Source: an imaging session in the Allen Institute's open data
# Interneurons in visual cortex keep signalling a still picture, and fidgets turn it up

A mouse at an early stage of training worked for about a quarter of an hour and then gave up. For the rest of the hour it faced stripes that stood motionless between switches, and the inhibitory neurons of its primary visual cortex went on describing them. These cells are often pictured as averaging over their neighbours and discarding detail. Here two thirds of them told apart gratings that should differ only in where the black and white bars lay, a detail that was useless for the task, and the signal lasted as long as the picture did.

Yet a change of picture was not what excited them most. A small shuffle on the running wheel excited them nearly three times as much as turning the stripes through a right angle. A mostly superficial third of them followed movement above all, and were also unusually active in the two brief periods without stripes.

## The circuit and the experiment

Cortical inhibition comes from a few families of cells. Parvalbumin (PV) cells inhibit the cell bodies of excitatory neurons, and somatostatin (SST) cells inhibit their dendrites. VIP cells mainly inhibit other interneurons, while Lamp5 cells spread slow inhibition through the top layer. In this four-month-old male, the calcium indicator jGCaMP8s was targeted to all inhibitory neurons. The families were therefore recorded together, and any family name attached to a cell below is a guess.

Eight planes, each 400 µm across and from 40 to 308 µm deep, were imaged about 11 times a second. They held 603 cells after possible duplicates were removed. Activity is given as ΔF/F, the percentage by which a cell's brightness exceeds its baseline. Differences in activity are given in percentage points, shortened to "points".

A static grating switched between vertical and horizontal 348 times, typically every 8.5 s, with no blank in between. A lick within a second of a switch earned water, licking too early postponed the switch, and occasional drops were free. Each orientation came in two versions, 180° apart. In the published protocol a bar edge lies at the centre of the screen (Groblewski et al., 2020), so the two versions should have black and white exchanged. I call this difference bar position. The mouse ran for only 5% of the session, and slowly, at up to about 12 cm/s.

## 1. Interneurons signal where the bars are, and keep signalling it

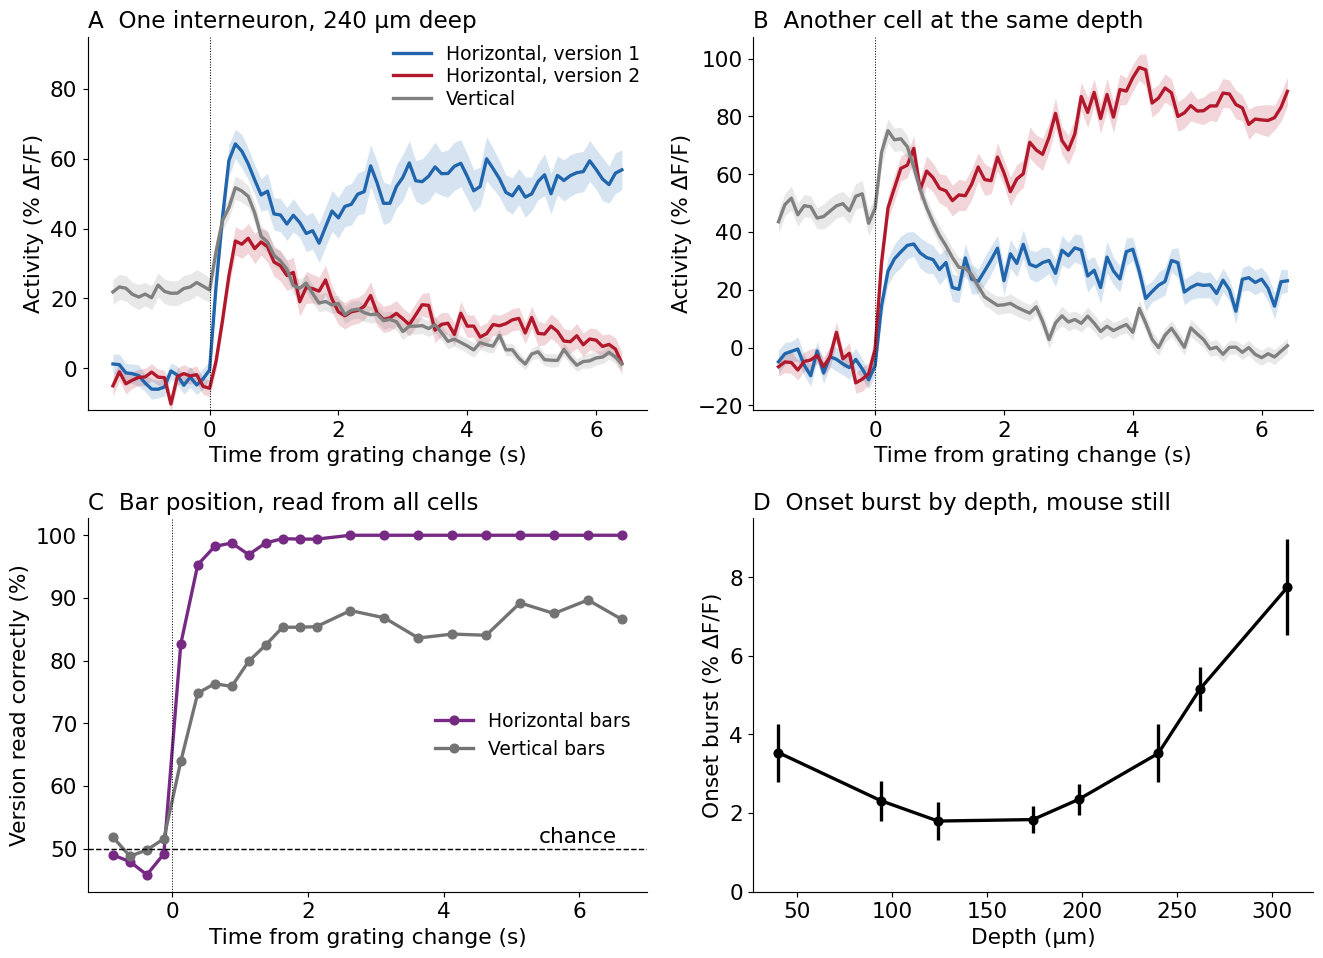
Two cells at the same depth could treat the two horizontal gratings as quite different pictures (panels A and B). Between 2 and 5 s after a change, 310 cells (51%) distinguished them, after allowing for movement, licking and reward. Of these, 165 favoured one version and 145 the other, though the balance depends on how movement is allowed for. The two vertical gratings were distinguished by 200 cells (33%), about four in five of them favouring the same version. In all, 396 cells (66%) distinguished at least one pair. With the labels shifted to the wrong presentations, typically no cell did.

Together the cells identified the horizontal version on all 174 presentations, each tested on data not used to learn their preferences. Twenty random cells were enough for 91%. The signal appeared within a quarter of a second (panel C) and was still flawless at the end of the 41 horizontal presentations that lasted over 12 s.

In selective cells, the gap between the preferred and the other version was 5 points at half a second, 13 at four seconds and 14 at eight. Much of that growth is probably calcium accumulating, because estimated firing showed an early peak and then a plateau. The persistence, however, needs the picture. Once the grating was replaced, the gap halved in under a second.

Neighbouring cells shared a horizontal preference in only 53% of pairs, which argues against a common glow from the surrounding tissue. That glow did favour one version, but subtracting it in full still left about 290 cells selective. Each cell probably receives an unequal mix of sustained inputs that signal light and dark at particular places. It could be reporting a bar edge, or simply the brightness of its own patch of screen.

Vertical bar position was read less well, on 89% of presentations. The cells' vertical preferences were also less stable between the two halves of the session (correlation 0.54, against 0.81 for horizontal). Gaze is a possible reason. In head-fixed mice 97% of rapid eye movements are roughly horizontal (King et al., 2023), which would move vertical bars across the retina and leave horizontal ones in place. This remains a guess: eye position was not available, and the vertical signal was no worse around small body movements than in stillness.

## 2. A broad burst marks the change, then horizontal bars dominate

On average, changes excited 458 cells (76%) and suppressed 31 (5%). The burst was half grown within one imaging frame and peaked at about 0.3 s. If the mouse kept still, it gave way to a trough at about 2 s, which fell below the starting level only when the new bars were vertical. Largely the same cells burst for all four gratings. Sham changes, in which the picture stayed the same, evoked nothing.

With the mouse still, the burst averaged 7.7 points at 308 µm, shrank to 1.8 at 124–174 µm and recovered to 3.5 in the top plane (panel D above). The deep peak fits fast feedforward inhibition close to layer 4, where most input from the thalamus arrives.

After the burst, activity was lopsided. Horizontal bars held 286 cells at a higher level, and vertical bars only 41. Mean activity was 14.0% under horizontal bars and 10.9% under vertical ones, and a similar gap remained when the mouse did not move. The deepest plane was the most even, with 40% of cells favouring horizontal and 22% vertical. Interneurons that pool many excitatory cells would turn a modest local bias into a large majority. But with two positions per orientation, the bias could also reflect where the bars happened to fall for this patch of cortex.

## 3. A slow, superficial group follows the body

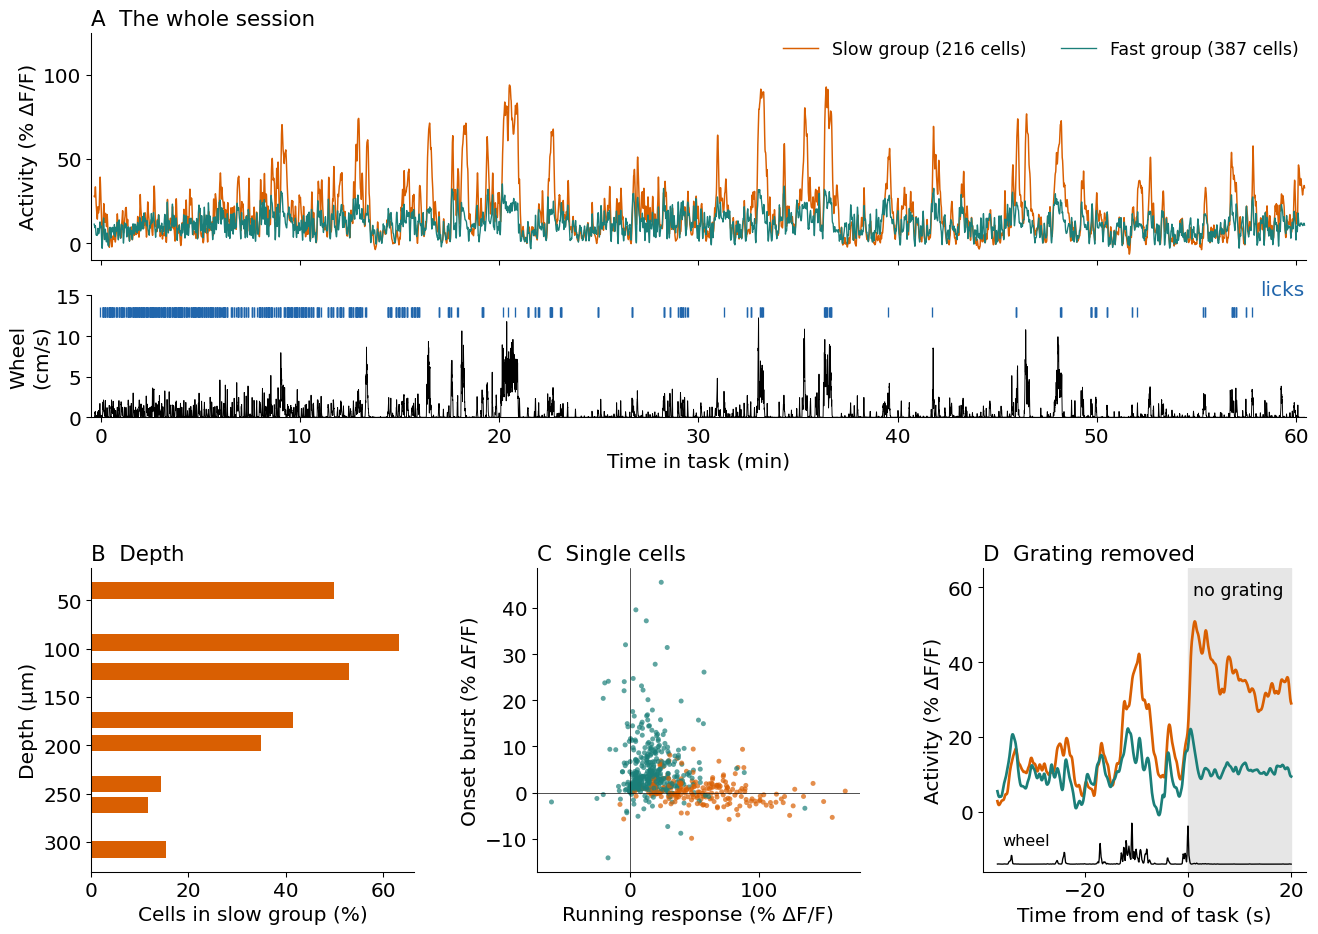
Sorted only by how their activity rose and fell together, the cells formed two broad groups, and 89% of cells fell on the same side in both halves of the session. The border was graded, however, and other ways of sorting moved it by up to about 90 cells. Finer divisions were much less repeatable.

One group of 216 cells swelled and subsided slowly (panel A). Its fluctuations lasted about 11 s, against 2.3 s for the other 387 cells, so I call them the slow and fast groups. Part of that slowness came from bouts of running, and away from them the figures were 5 and 1.7 s. The slow group made up 56% of cells at 40–124 µm and 14% at 240–308 µm (panel B).

Running excited 520 cells and suppressed only 13, but it raised the typical slow cell by 51 points and the typical fast cell by 14. The onset burst went the other way, averaging 0.3 points in the slow group and 5.3 in the fast group when the mouse was still. Few cells were strong at both (panel C). Movement and licking predicted 41% of a typical slow cell's variation, and the gratings 2%. For a fast cell the shares were 16% and 6%. The slow cells were not blind, however: 44% carried some signal about horizontal bar position.

Slow cells also acted as a unit. Pairs of them correlated at 0.49, against 0.26 for pairs of fast cells, which resembled each other no more than they resembled slow cells. With the effects of gratings and movement removed, the figures were still 0.24 and 0.12. Across all cells, this leftover coupling fell only from 0.14 between near neighbours to 0.10 beyond 300 µm. That suggests a widely broadcast input, such as an arousal signal carried by acetylcholine or noradrenaline, or the drive from movements that the wheel missed.

In other work, VIP cells, Lamp5 cells and the rarer Sncg cells were on average more active during running (Bugeon et al., 2022). My guess is that they make up most of the slow group, and that PV and SST cells make up most of the fast one. Some of the slowness may lie in how these cells clear calcium. The near absence of suppression agrees with the finding that running excites VIP, SST and PV cells alike when there is something to see (Pakan et al., 2016).

## 4. The slow group rose when the picture went away

When the grating went off at the end of the task, presumably leaving a blank grey screen, the slow group jumped and stayed high (panel D above). It averaged 35% over 18 s in which the wheel did not move. In the 73 stillest stretches of that length with a grating present, it typically sat near 10% and never averaged more than 27%. The fast group's average stayed within its usual range. The mouse did jerk the wheel as the grating vanished, but the slow group was still at 33% more than 15 s later.

The start of the session showed the reverse. The slow group averaged 25% before the first grating and 11% over the first five minutes of the task. These are only two brief episodes, and surprise at the end of the task could contribute to the second.

Activity without a stimulus had something in common with running: the cells that the blank screen raised most tended to be those that running raised most (correlation 0.56). It had less in common with the task as a whole. The pattern of which cells fluctuated together matched the task's pattern at 0.28, whereas equally short pieces of the task matched at 0.62.

High-contrast drifting gratings are known to suppress VIP cells, probably through SST cells (Millman et al., 2020). The slow group may thus have spent the hour under steady inhibition from the picture, which a test based on grating changes would miss. Of the 38 cells (6%) that neither responded to changes nor told the gratings apart, 30 belonged to the slow group. These cells were far from silent. They rose with running, and on the blank screen, as much as other slow cells did.

## 5. A fidget outweighs a change of scene, and amplifies the scene

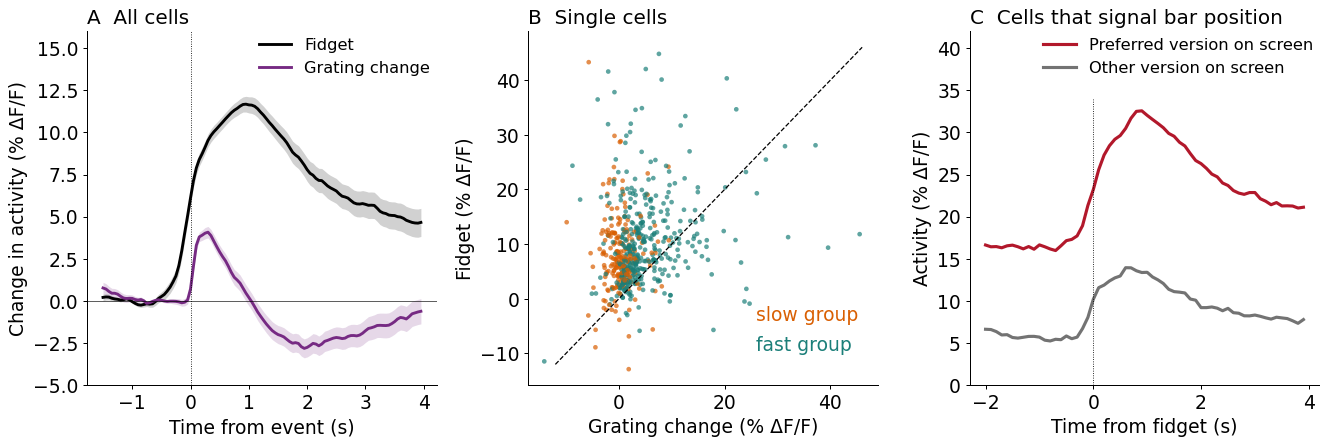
On 141 occasions, well away from any change, the mouse stirred after at least two seconds of stillness. It typically rocked the wheel through 1.7 cm and ended up only 0.3 cm from where it began. These fidgets excited 548 cells (91%) and suppressed 12. Unlike running, they raised the slow and fast groups about equally. The mean rise was 9.6 points, against 3.5 for a grating change seen by a still mouse (panel A). The fidget was the stronger event for 84% of cells. Fidgets with no licking gave almost as much, 8.6 points. A change, however, only swaps one strong picture for another. The lasting difference between a cell's best and worst grating averaged 8 points, close to the effect of a fidget.

Activity had reached a third of its peak 0.1 s, about one imaging frame, before the wheel clearly moved. The drive therefore probably accompanies the command to move, although unmeasured face movements may have come earlier. A shift of the brain under the microscope should brighten some cells and dim others, which fits poorly with so one-sided a response. Most of the cells, 452, remained excited after full subtraction of the surrounding glow.

A fidget might simply jog the eyes and so refresh the image. Two results argue against that as the main cause. Sideways eye movements should matter far more for vertical bars, yet fidgets were about equally effective with either orientation (10.1 points for vertical, 9.2 for horizontal). And fidgets and changes favoured different cells (panel B). Each pattern was highly repeatable (correlation 0.96), but the two matched each other at only 0.20.

The fidget response nevertheless depended on the picture. Among 142 cells whose horizontal preference was established on other presentations, a fidget added 12 points when the preferred version was showing and 7 when it was not (panel C). The gap between versions widened by 47%, against 17% over matched moments of stillness. The gap between the vertical versions widened about as much. Movement therefore acts partly as a gain on the standing visual signal. It may strengthen the visual input itself, or bring already driven cells into a steeper part of their firing range. A nonlinear response of the indicator could also contribute.

## 6. Activity dips as the mouse starts to drink

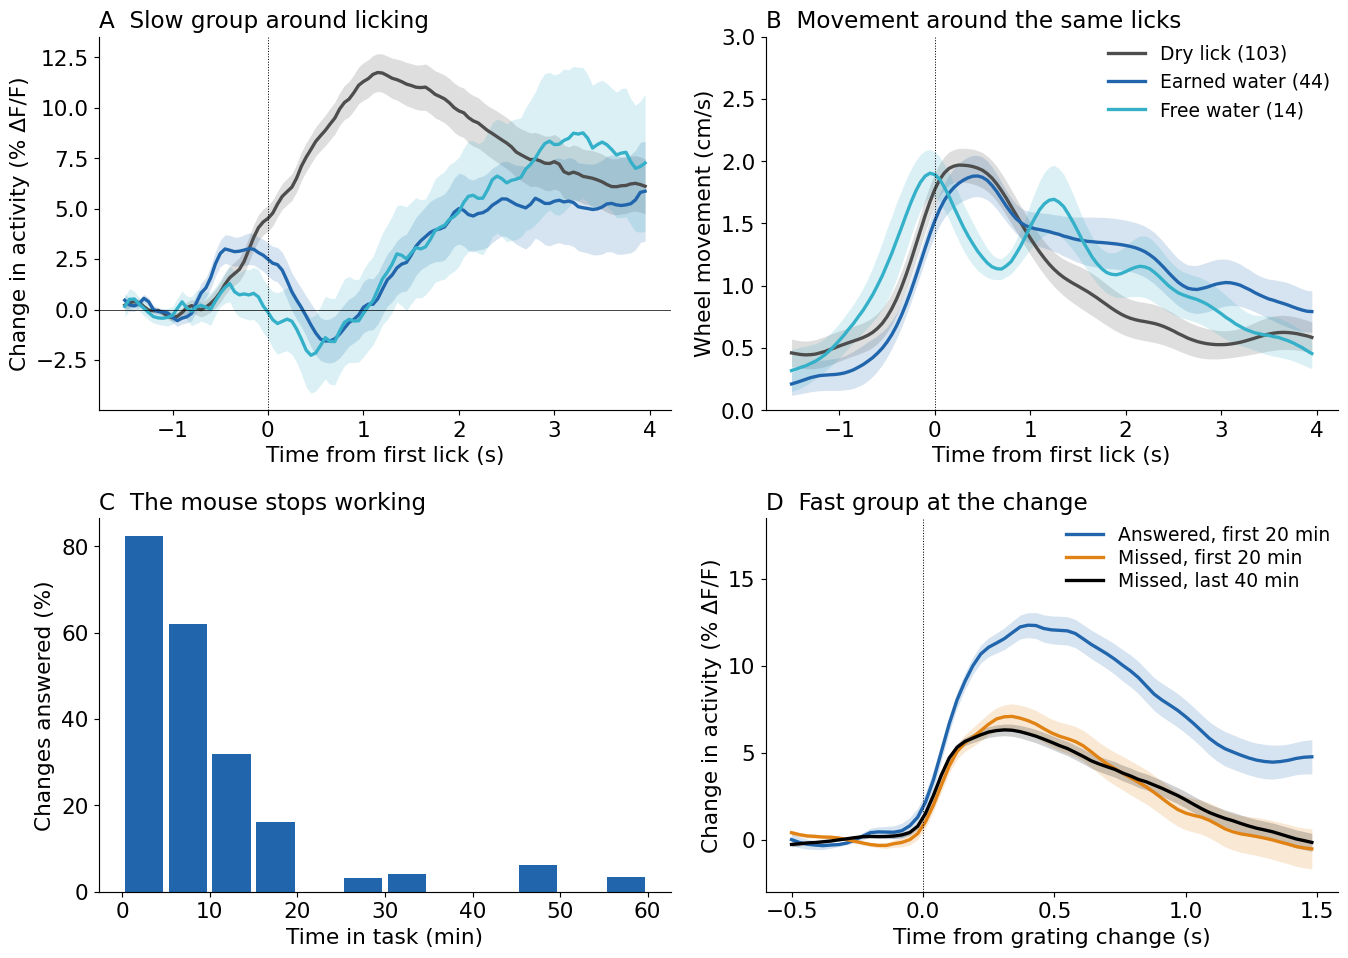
Licking came with a shuffle of the wheel, so it should have excited the slow group. Dry licks did, raising it by 10.2 points at 0.5–1.2 s after the first lick (103 bouts). Licks that earned water did not: the change was −0.7 points (44 bouts; panel A). Free drops gave the same result (14 bouts). The wheel moved about as much with water as without (panel B). The effect was widespread, with 350 cells less active after earned water than after a dry lick and only 24 more active. The fast group and the surrounding glow dipped too. The cells that lost most were not especially those that fidgets excited most, so water did not simply cancel the movement signal.

Water always followed a grating change, and the trough after a change explains part of the difference. Allowing for it still left a gap of 8 points in the slow group, and about 270 cells less active with water. Moreover, 20 dry bouts that came just too late after a change raised the group by 8.1 points. The pause was brief, and 2–4 s after earning water the slow group was 5 points above its starting level.

This was unexpected, because reward rapidly activates most VIP cells across the cortex during early learning of an auditory task, although the responses in visual cortex tend to be slower (Szadai et al., 2022). If the slow group is rich in VIP cells, their rise came later with water than without. One guess is that settling to drink interrupts the arousal that accompanies an attempt. Another is that a dry lick adds a signal of its own about the missing reward. Rewarded bouts also held twice as many licks in their first second, so reward cannot be separated from the act of drinking or from any brain movement it causes.

## 7. The mouse quits, but its interneurons keep seeing

In the first ten minutes the mouse answered 27 of 38 changes (71%), where its spontaneous licking would have scored about 28%. In the last forty minutes it answered 5 of 227 (panel C above). It also left 13 of 20 free drops unlicked for at least five seconds, which points to lost motivation.

The fast group's early response to a missed change was 5.2 points in the first twenty minutes and 5.2 in the last forty (panel D). Preferences learned from the first twenty minutes still identified the orientation on 94% of later presentations. Overall activity changed little. The slow group averaged 16% in the first ten minutes and 18% in the last forty, when the mouse ran more, and the fast group averaged 11% in both. Away from running, the slow group slipped from 14% to 11% and the fast group from 11% to 9%.

Answered changes did evoke more, 8.4 points within the first quarter second, well before the typical lick at 0.66 s. With early wheel movements and early licks excluded, part of the advantage remained (7.3 against 5.1 points), but it was not detectable in the first 0.1 s. Answered changes also came earlier in the session and tended to start from lower activity, and allowing for both left only an uncertain advantage of about 1 point. Because these cells become active ahead of movement, any extra response may be the start of the answer as easily as its cause. The failure to respond probably arose beyond this circuit, which still held the information the task required.

## What this suggests about the circuit

In this one mouse, the interneurons' activity had three separable parts: a brief, broad burst when the scene changed, a lasting and cell-specific pattern that described the scene, and a large movement signal that amplified that pattern. The burst was strongest in depth, and the response to running was strongest near the surface. If the excitatory cells receive inhibition as patterned as this, it could be subtracting the unchanging scene piece by piece, so that a new one stands out. That is a conjecture, and testing it would need the excitatory cells recorded alongside.

